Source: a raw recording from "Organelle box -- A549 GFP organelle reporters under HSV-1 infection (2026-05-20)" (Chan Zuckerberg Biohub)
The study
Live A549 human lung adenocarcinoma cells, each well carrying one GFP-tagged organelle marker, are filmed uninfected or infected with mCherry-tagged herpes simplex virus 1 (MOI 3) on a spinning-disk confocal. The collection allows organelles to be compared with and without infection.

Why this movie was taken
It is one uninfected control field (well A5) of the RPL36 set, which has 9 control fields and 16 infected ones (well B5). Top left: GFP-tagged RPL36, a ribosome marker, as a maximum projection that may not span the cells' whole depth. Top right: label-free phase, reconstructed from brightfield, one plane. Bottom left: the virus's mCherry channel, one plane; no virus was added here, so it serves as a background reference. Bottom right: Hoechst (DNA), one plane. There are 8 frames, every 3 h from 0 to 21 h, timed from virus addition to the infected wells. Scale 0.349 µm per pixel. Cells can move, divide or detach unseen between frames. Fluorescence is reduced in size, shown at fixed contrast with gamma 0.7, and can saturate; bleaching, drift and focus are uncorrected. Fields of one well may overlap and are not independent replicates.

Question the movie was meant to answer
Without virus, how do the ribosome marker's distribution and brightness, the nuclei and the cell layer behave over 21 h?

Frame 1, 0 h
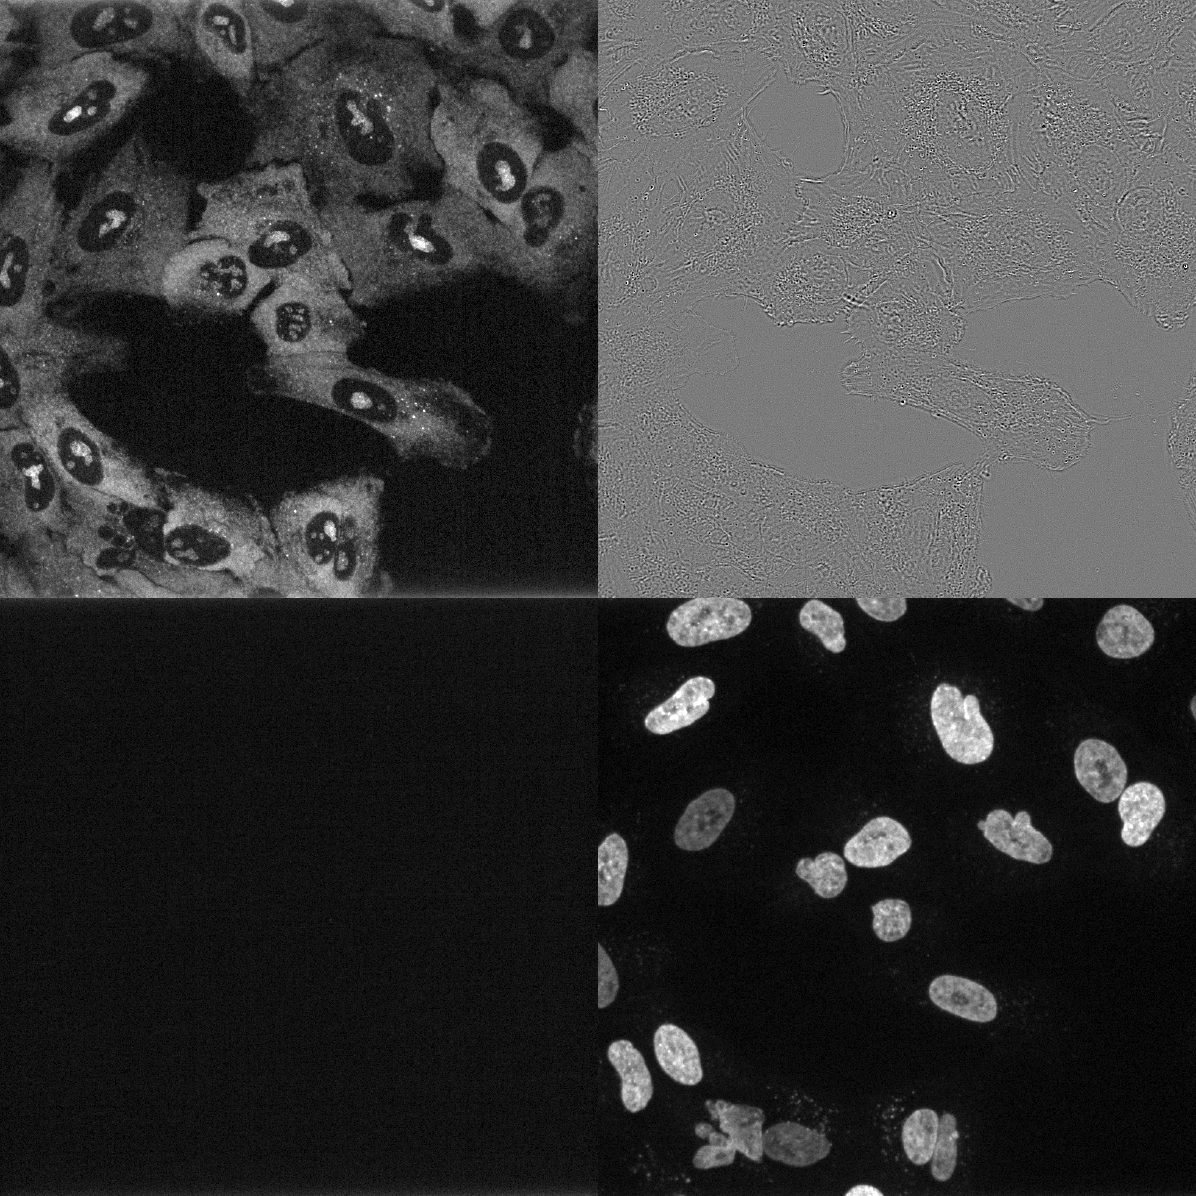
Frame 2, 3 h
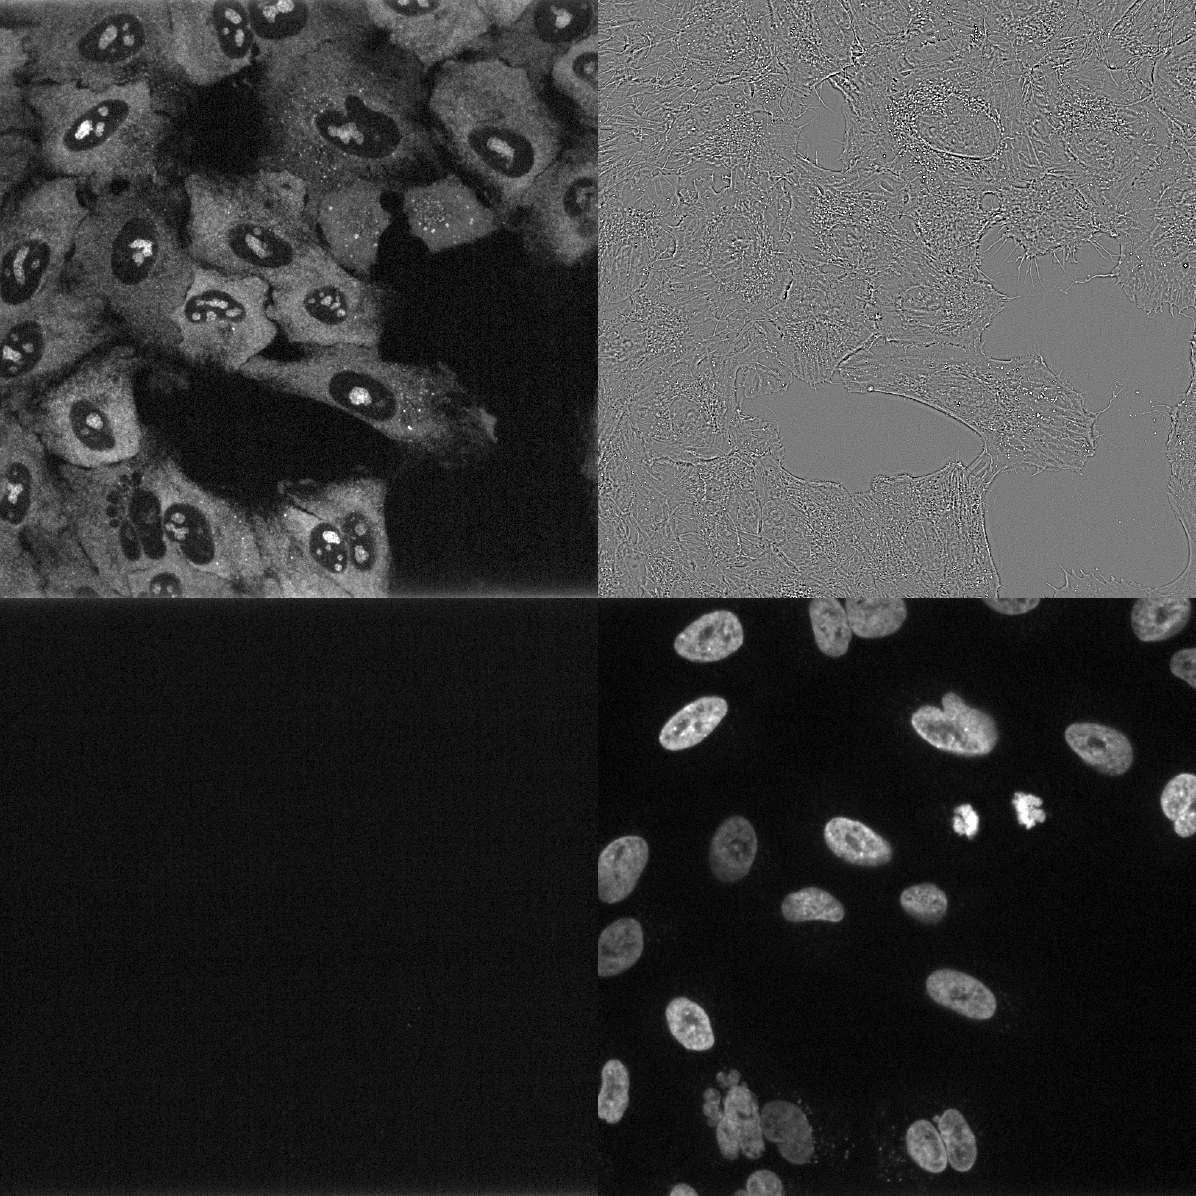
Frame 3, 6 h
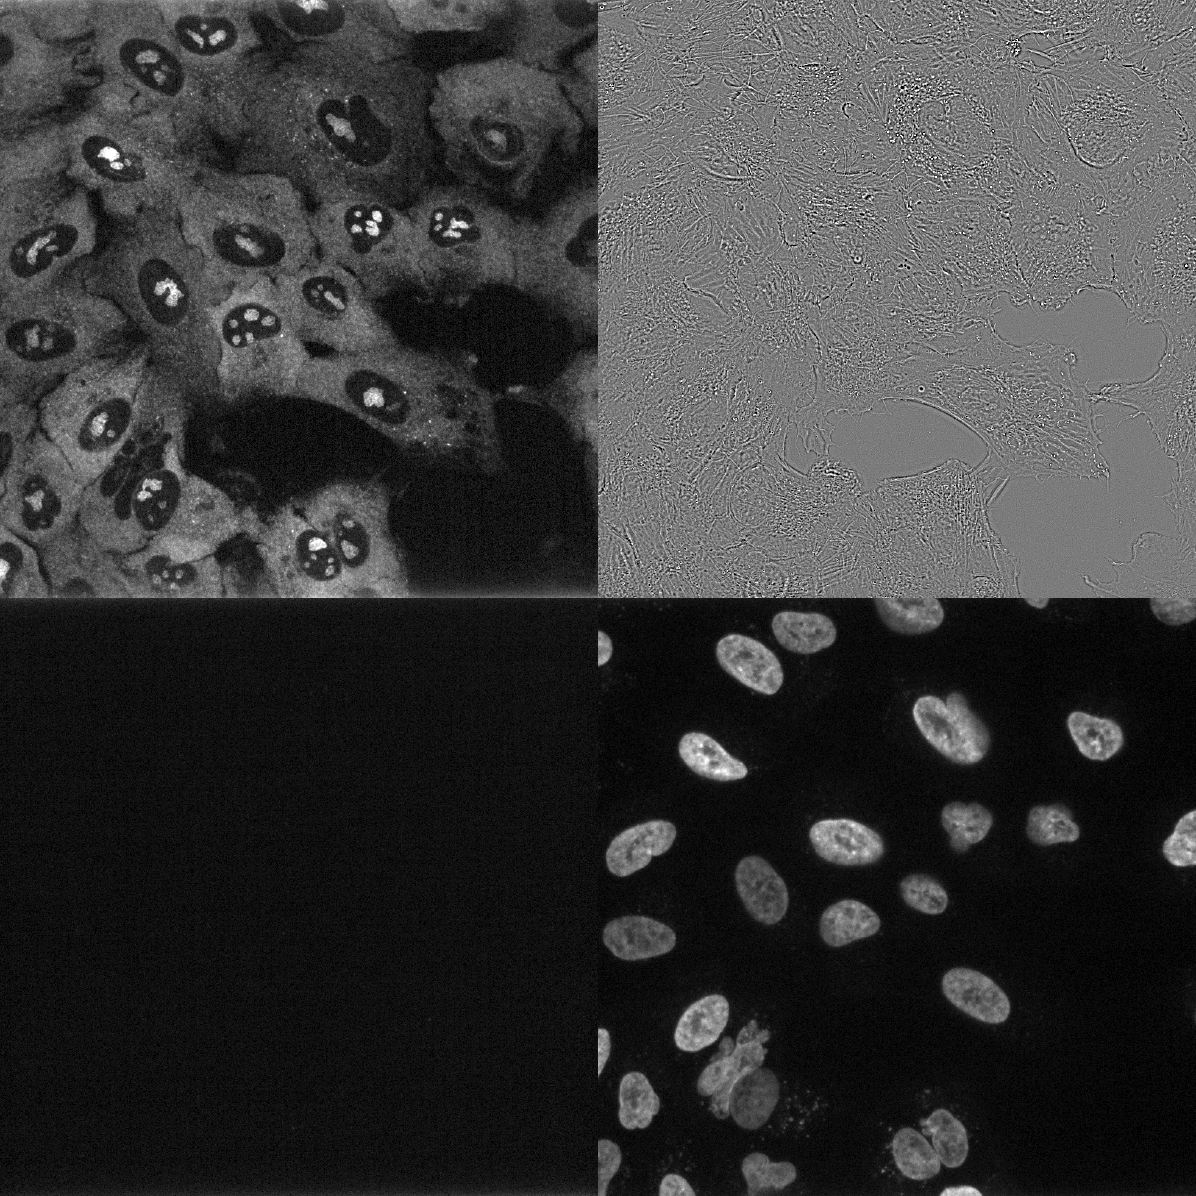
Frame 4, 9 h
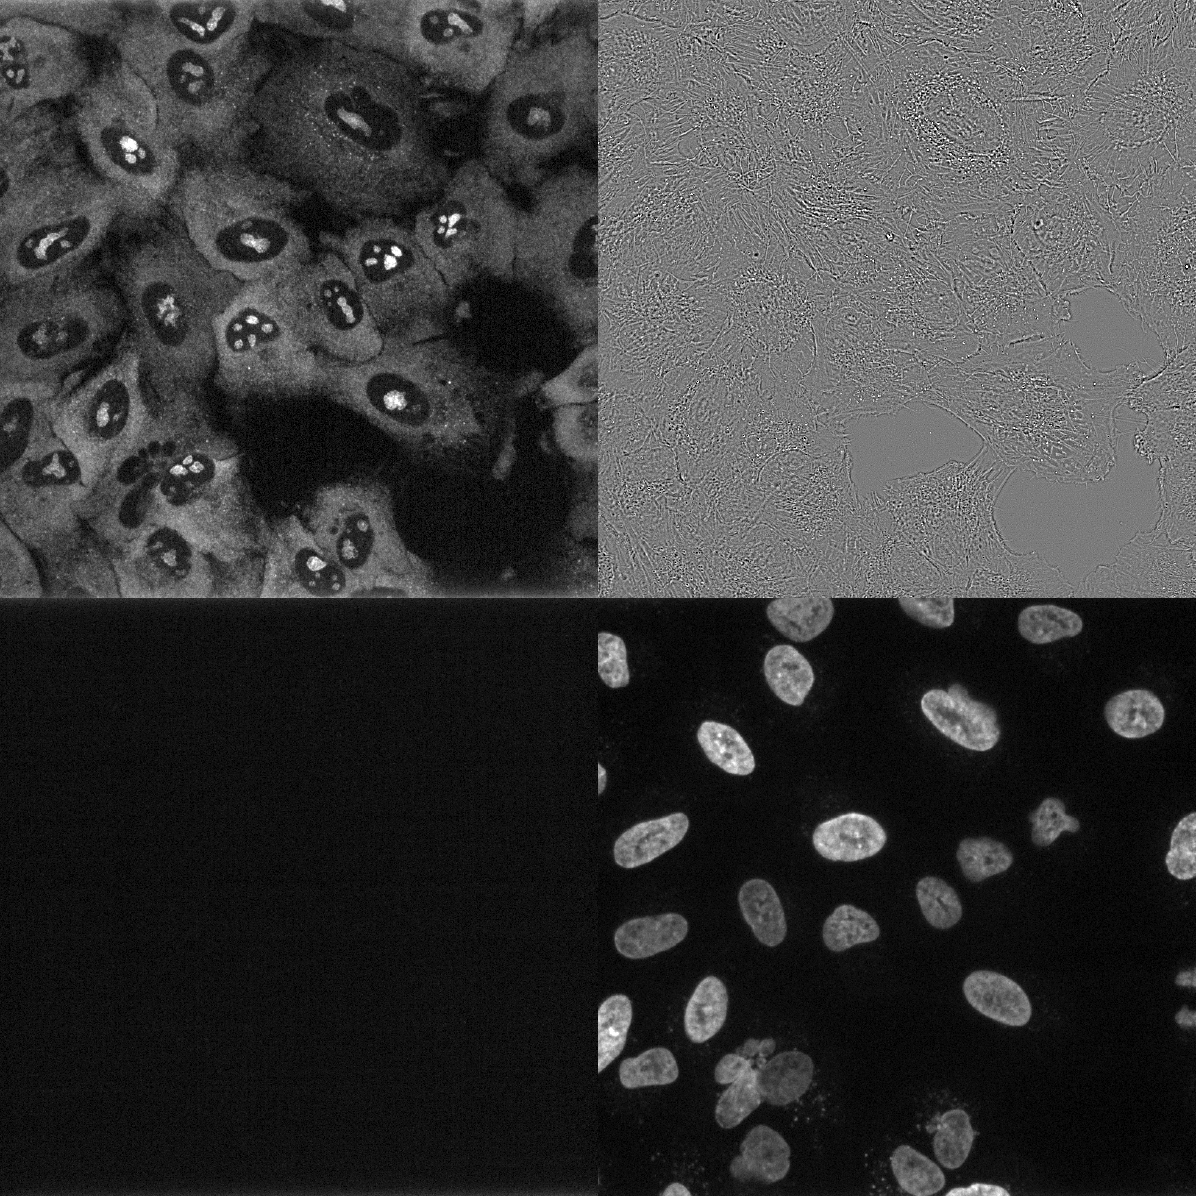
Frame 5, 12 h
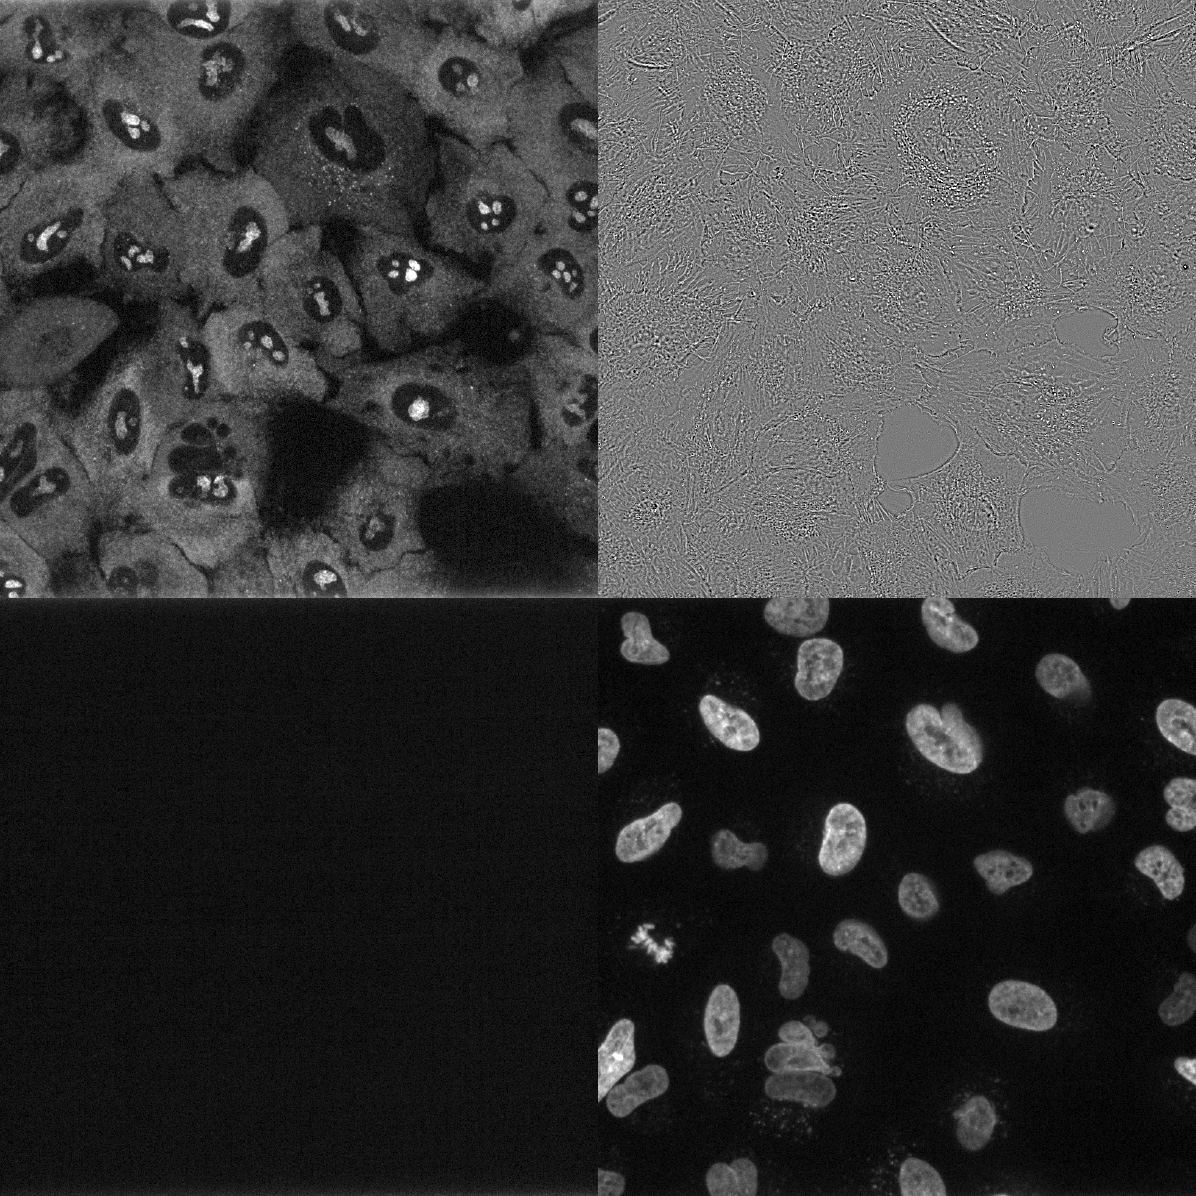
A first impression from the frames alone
A fragmented nucleus lasts at least 12 h, probably enters mitosis and yields two viable, misshapen nuclei. Seen: the many-lobed nucleus rearranges from 0 to 12 h without losing its cytoplasm. At 15 h it and its neighbour are replaced by two ragged, condensed chromatin masses, one with ring-like pieces. At 18 h four interphase nuclei occupy the site, and the upper two are lobed, still so at 21 h. Known: multilobed or multimicronucleated nuclei often follow mitotic slippage or segregation errors, and many such cells arrest or die. Inference: this cell passed whatever checkpoint it faced, and abnormal nuclear architecture was re-formed in both daughters, through missegregated chromosomes, a lamina defect or cytoskeletal force. Division itself fell between frames, so lineage rests on position, Hoechst brightness and nucleolar state.

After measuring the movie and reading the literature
A fragmented nucleus probably divides into two lobed nuclei
In an uninfected lung cancer cell culture, one cell whose nucleus looked broken into lobes for 12 hours very probably went through cell division and left two intact but lobed nuclei; neighbouring divisions often make lobed daughters too, so one case cannot show that the shape was inherited.

What cannot be shown comes first: the division was not filmed, DNA content and nuclear topology are unresolved in one Hoechst plane, and no lamin or spindle marker exists. The claim concerns one cell.

For 0-12 h a nucleus at the lower edge is split into large lobes and satellites in intact cytoplasm, against a smooth, dimmer neighbour. At 15 h both are condensed chromatin, the upper in a retracted cell with retraction fibres. At 18 h four interphase nuclei are there, with no corpse.

The lineage is inferred at about 90%. The fragmented nucleus has 2.5-2.7 times its neighbour's Hoechst and the upper daughters 3.0 times the lower pair's, but the mitotic figures only 1.4. Nucleolar RPL36 is weak in the lobes (82-155) and in the upper daughters (134-237), strong in the neighbour from 3 h (456-732) and its daughters (562-915). At 0 h the neighbour was weak as well, so this is not a fixed mark. Cytoplasmic GFP links 15 to 18 h but not 12 to 15 h. No nucleus was in place at 15 h to move in as the right-hand daughter.

Was the shape re-formed? I counted 10 other divisions in four fields of the well. At the first interphase frame 8 of 20 daughters were as lobed as one of these two or more, and 4 of 10 divisions had a daughter below 0.90, two of them from smooth mothers. Lobing after mitosis is thus ordinary here. At the next frame, however, both daughters fell to 0.82-0.83; only 1 of 9 well-outlined others was as low, and in none of four complete pairs were both. A tendency carried by the mother is therefore neither shown nor excluded: I favour ordinary lobing at about 55%. A lobed mother in A_5_7 gave one lobed and one smooth daughter plus a micronucleus; a blebbed mother here gave smooth daughters. The two other fragmented nuclei followed did not divide in view. The ring and clump at 15 h may be missegregation or a tilted prometaphase.

Nearest known: RPE1 cells with misshapen or micronucleated nuclei cycle when p53 is compromised, multinucleate ones arrest (PMC8035210); micronucleated HeLa cells often divide (PMC9968706); slippage-born nuclei re-form irregularly (PMC13672370). The record has no paper. What is left is a spontaneous A549 example, a new case of a known kind. Dense 3D imaging with lamin and nucleolar markers, over many such cells, would decide whether shape or nucleolar state passes to daughters.

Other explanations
1. Death at 15 h with other cells moving in. For: ragged, ring-containing chromatin. Against: no debris, intact cytoplasm, retraction fibres, four nuclei with matching marks. About 5%.
2. F and N daughters swapped. For: 15 h Hoechst ratio only 1.4; N was also dim in nucleoli at 0 h. Against: Hoechst and nucleolar differences at 12 and 18 h, GFP at 15-18 h. About 5%.
3. Missegregation produced the lobes. Ring and clump fit, but a tilted prometaphase gives a ring in one plane. V shows missegregation (a micronucleus) with a lobed daughter in this well. Not tested; about 35%, overlapping with both main readings.
4. Lamina defect or soft nucleus, as after mitotic slippage. Fits both F daughters deforming further at 21 h. Untested; about 20%, overlapping.
5. Hoechst or light damage: no unstained control; could contribute to lobing in all divisions.
6. F multinucleate rather than lobed: unresolved in one plane.

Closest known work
Nearest, passages opened: PMC8035210 (Hart 2021). RPE1 cells with drug-induced nuclear atypia followed singly: misshapen and micronucleated cells cycle if p53 is compromised, multinucleate ones arrest, and transcription is uneven between compartments. Same: fate of atypical nuclei. Differs: drug-induced, RPE1. A549 is usually p53 wild type (background knowledge), so division here would be an exception.
PMC13672370 (passages opened): slippage-born nuclei are irregular in G1 and still in the next G2; solidity before and after mitosis; deformation by microtubules. Differs: origin of our cell unknown; a later two-way division was not in the passages read.
PMC9968706 (passages opened): many micronucleated HeLa cells divide; micronuclei persist (75-89%) or are reincorporated. Differs: drug-treated, micronuclei.
PMC13761373 (only its abstract came back): blebs form within 12 h of mitotic exit.
PMC7502055, PMC6505630, PMC9957731: abstracts only.
Left as new: one spontaneous, untreated A549 example with both daughters lobed; not a new principle.

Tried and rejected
- Automatic F/N watershed: wrong at 6 and 9 h and 12 h; ellipses used instead.
- My first claim that lobed daughters make F's pair unremarkable: narrowed after a 10-division count.
- Outlines dropped after viewing a check: N1, M1, M2, Q1, Q2 at the second frame (merged or cut); the printed '6 of 14' and '8 of 14' there include them and are not used. 
- Hoechst as ploidy: rejected (one plane, changing dye, gamma-coded 8-bit).
- Saturation: 0-0.1% in the objects used. Repeated frames or jump: none seen; neighbours move smoothly.
- Projection and sampling: Hoechst is one plane, so lobes may join out of plane and a chromosome ring may be a tilt effect. GFP is a maximum projection of possibly partial depth, which could miss nucleoli above its range; the dim state over 7 frames in 3 nuclei makes that unlikely, not impossible. Averaging was not used. 3 h sampling hides the division.
- Nucleolar loss as a trait of fragmented nuclei: rejected.

